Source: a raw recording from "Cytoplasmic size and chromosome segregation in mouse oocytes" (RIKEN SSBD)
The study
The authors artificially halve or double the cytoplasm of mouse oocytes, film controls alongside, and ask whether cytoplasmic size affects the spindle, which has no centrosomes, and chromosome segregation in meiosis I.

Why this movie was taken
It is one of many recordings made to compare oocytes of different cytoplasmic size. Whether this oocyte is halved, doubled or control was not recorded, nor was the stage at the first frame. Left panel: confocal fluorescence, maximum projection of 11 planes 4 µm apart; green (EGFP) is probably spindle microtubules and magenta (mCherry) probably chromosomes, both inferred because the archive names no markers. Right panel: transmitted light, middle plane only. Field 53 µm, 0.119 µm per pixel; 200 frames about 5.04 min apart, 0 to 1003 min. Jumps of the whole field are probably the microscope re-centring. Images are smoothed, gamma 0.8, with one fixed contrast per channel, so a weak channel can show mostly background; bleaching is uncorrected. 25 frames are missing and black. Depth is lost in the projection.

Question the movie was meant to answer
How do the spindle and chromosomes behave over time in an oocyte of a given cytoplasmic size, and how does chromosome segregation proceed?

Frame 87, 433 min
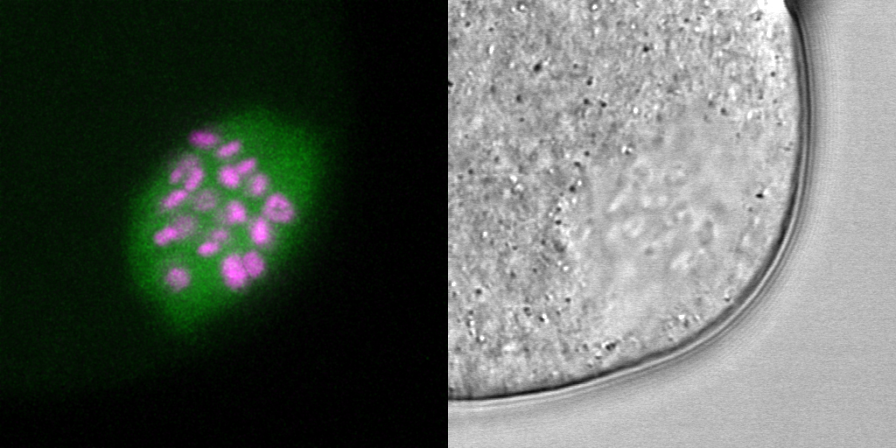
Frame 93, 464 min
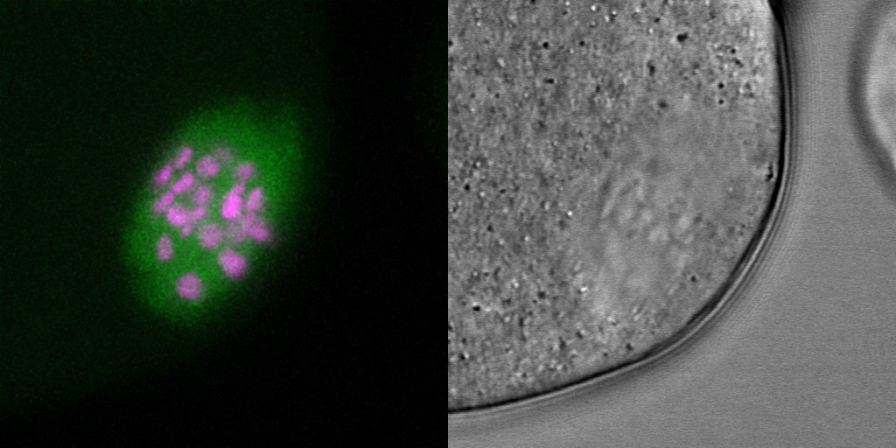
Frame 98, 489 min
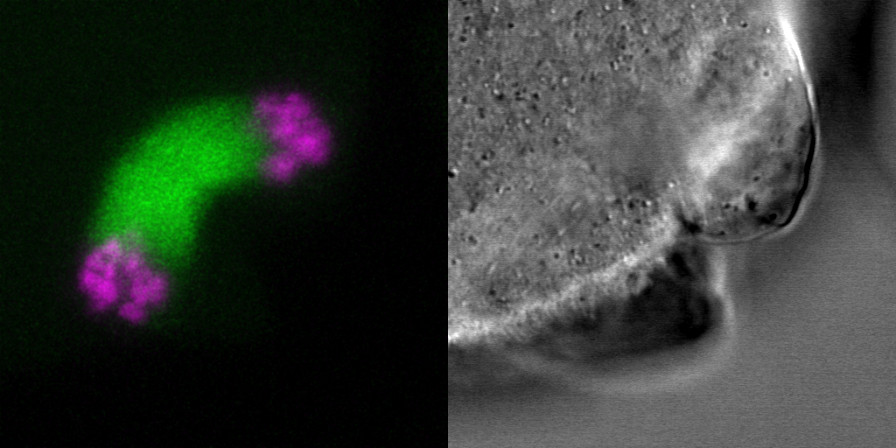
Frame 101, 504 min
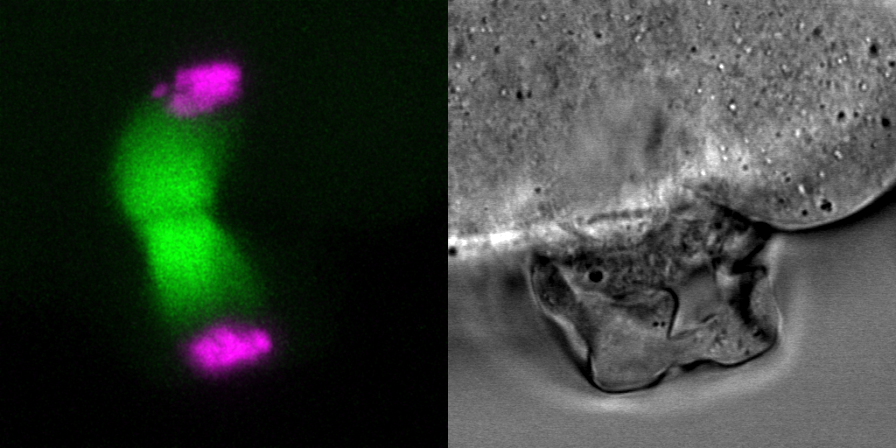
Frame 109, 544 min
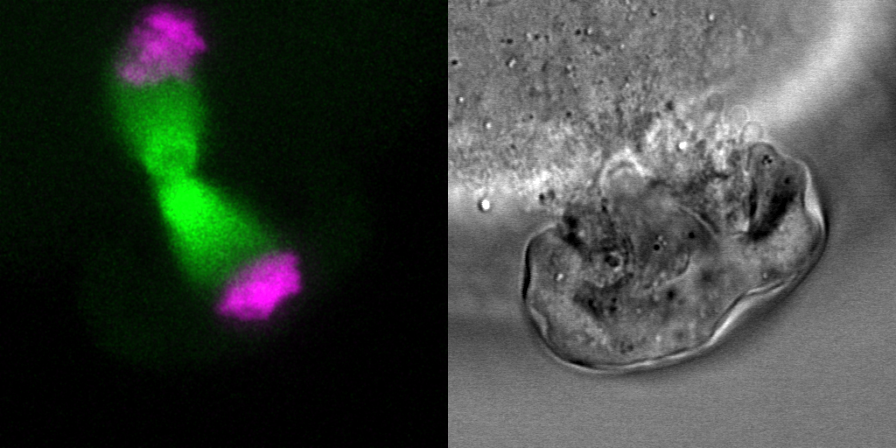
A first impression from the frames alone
Two cortical bulges form, and the initially less distinct one appears to become the polar body. Seen: by 484-489 min the cortex bulges near both homologue sets, with a notch between them. By 504 min one bulge is an enlarged, folded polar body and the other has flattened. Following the curved spindle's turn suggests that the clearer early bulge belonged to the retained set. Known: in mouse meiosis II, both chromatid sets polarise the cortex and furrow-driven rotation selects one. Inference: the same competition can operate in meiosis I when the spindle lies parallel to the cortex, rather than arriving pole-first as in the usual description.

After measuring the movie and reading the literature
Egg makes two bulges, keeps only one
In this mouse egg the first-division spindle lies almost flat under the surface; a bulge forms by each chromosome set, the spindle swings round, the first bulge sinks back, and the other becomes the polar body.

What was not testable comes first: no actin, Cdc42 or RhoA was imaged and the z-stack is unavailable, so cause and true depth are open. In the usual account of meiosis I the spindle reaches the mouse oocyte's surface pole-first and one chromosome set leaves in a single protrusion. Here the spindle lies almost flat under the cortex in projection when anaphase begins. The cortex is smooth at frames 93-94. At 95 a clear bulge stands beside the upper-right homologue set, with a blurred skirt beside the other. The spindle turns, and by frame 101 the lower-left set is in a large folded polar body while the upper-right set is back in the egg and its bulge is only a shoulder.

Could single-plane imaging have produced this? In part: the lower bulge is out of focus at first. The faint green cytoplasm in the maximum projection gives an outline that does not depend on focus, though it can hide bulges facing the viewer. It shows a notch deepening from about 1 to 9 um between frames 94 and 99, and excess over a fitted circle, upper and lower, of 5.2 and 2.7 um at 95, 4.9 and 5.1 at 98, 6.9 and 11.1 at 99. The lower lobe is secure only from 98. The later collapse rests on the images, because the fit then fails. The axis turns continuously by about 56 degrees from 98 to 101, so the identity of the sets is secure. The observation is confirmed.

Two of four oocytes show it. L28 repeats it by eye and axis angle, again keeping the set under the first bulge; its outlines could not be measured. L34 is not testable. L15 has two lobes and a furrow but barely turns and makes a very large polar body, which counts against a general rule.

The sequence matches anaphase II, where two protrusions form, a central furrow makes the arrangement unstable, the spindle rotates and one protrusion collapses (PMC8448345). Oblique spindles in meiosis I are also published, dividing almost equally or, if one pole anchors, unequally (PMC6168559). What remains new, in the passages read, is a temporary second bulge by the retained set in meiosis I: a new case of a known kind, with the mechanism borrowed from meiosis II by inference.

I looked for a reversal of the meiosis II tendency to extrude the set nearer the cortex. It does not hold up: in the main movie the two distance measures disagree. Only the order of the bulges, in two oocytes, remains as a lead. The source paper could not be read beyond its abstract.

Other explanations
1. Post-anaphase migration with one pole anchoring and making its own protrusion, the published meiosis I account for non-perpendicular spindles (PMC6168559 Fig 8f by text and caption). For: same stage, geometry and outcome. Against: does not by itself explain a bulge by the retained set. Can act together with the best explanation. 20% as sole cause.
2. Furrow indentation with passive shoulders rather than active protrusions. For: L15 shows a notch with lobes. Against: upper outline rises about 3.7 um above its baseline at frame 95, before the notch is measurable; pressure-driven bulging is not excluded. 15%.
3. Focus or fold artefact. For: the lower bulge is out of focus at 95-98, so its early indistinctness is partly focus, and its outline excess is small until 98. Against: projected outline shows two lobes at 98, both in focus at 99. 5%.
4. Whole-oocyte rotation only. Some may be present; but the axis changes relative to the cortex (tilt 2 to 37 degrees) and the retained set moves inward. Under 5%.
5. Spindle already pole-first in depth. Not excludable without the z-stack; in-plane separation of 23.9-26.3 um at 97-98 makes it unlikely in the main movie. Less secure in L28 (about 18 um at 93-95).

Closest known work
Nearest, same sequence: PMC8448345 (opened), mouse anaphase II: two protrusions, central furrow, rotation, collapse of the protrusion over the internalised set; the extruded set tends to start nearer the cortex (76.4%). Differs: meiosis II.
Nearest, same stage: PMC6168559 (opened), mouse meiosis I: untreated non-perpendicular spindles near the cortex furrow early on the near side, then divide almost equally, or, if one pole anchors, protrude and divide unequally (n=13). Differs: the passages read mention two protrusions only for meiosis II; its movies were not viewed. It also cites a claim of a parallel spindle rotating in meiosis I (Elbaz 2010, not opened).
PMC3179692 (opened): meiosis II cap protrusion, one-sided furrow, rotation. PMC3690527 (opened): Cdc42-GTP cap over segregated homologues in anaphase I; two protrusions in anaphase II. PMC7341875 (opened): keyword passages gave only methods. PMC3256179 (opened): symmetric meiosis I; no two-bulge selection in passages read.
Left as new: a temporary second bulge beside the retained homologue set in meiosis I, in 2 of 4 oocytes.

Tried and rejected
L28 notch depth failed from frame 97 because a touching neighbour merges into the outline (41-75 um); L28 circle-fit excess is unreliable for the same reason and because its second-bulge values are not separable. Set positions before frame 95 split a single plate in two and are not used as set identities. Fitted diameters near the spindle (58-77 um) vary too much within a movie to assign halved, control or doubled. Tilt after frame 101 uses the polar-body membrane. The claim that the retained set was nearer the cortex was dropped because two measures disagree. A last literature search was refused at the limit.

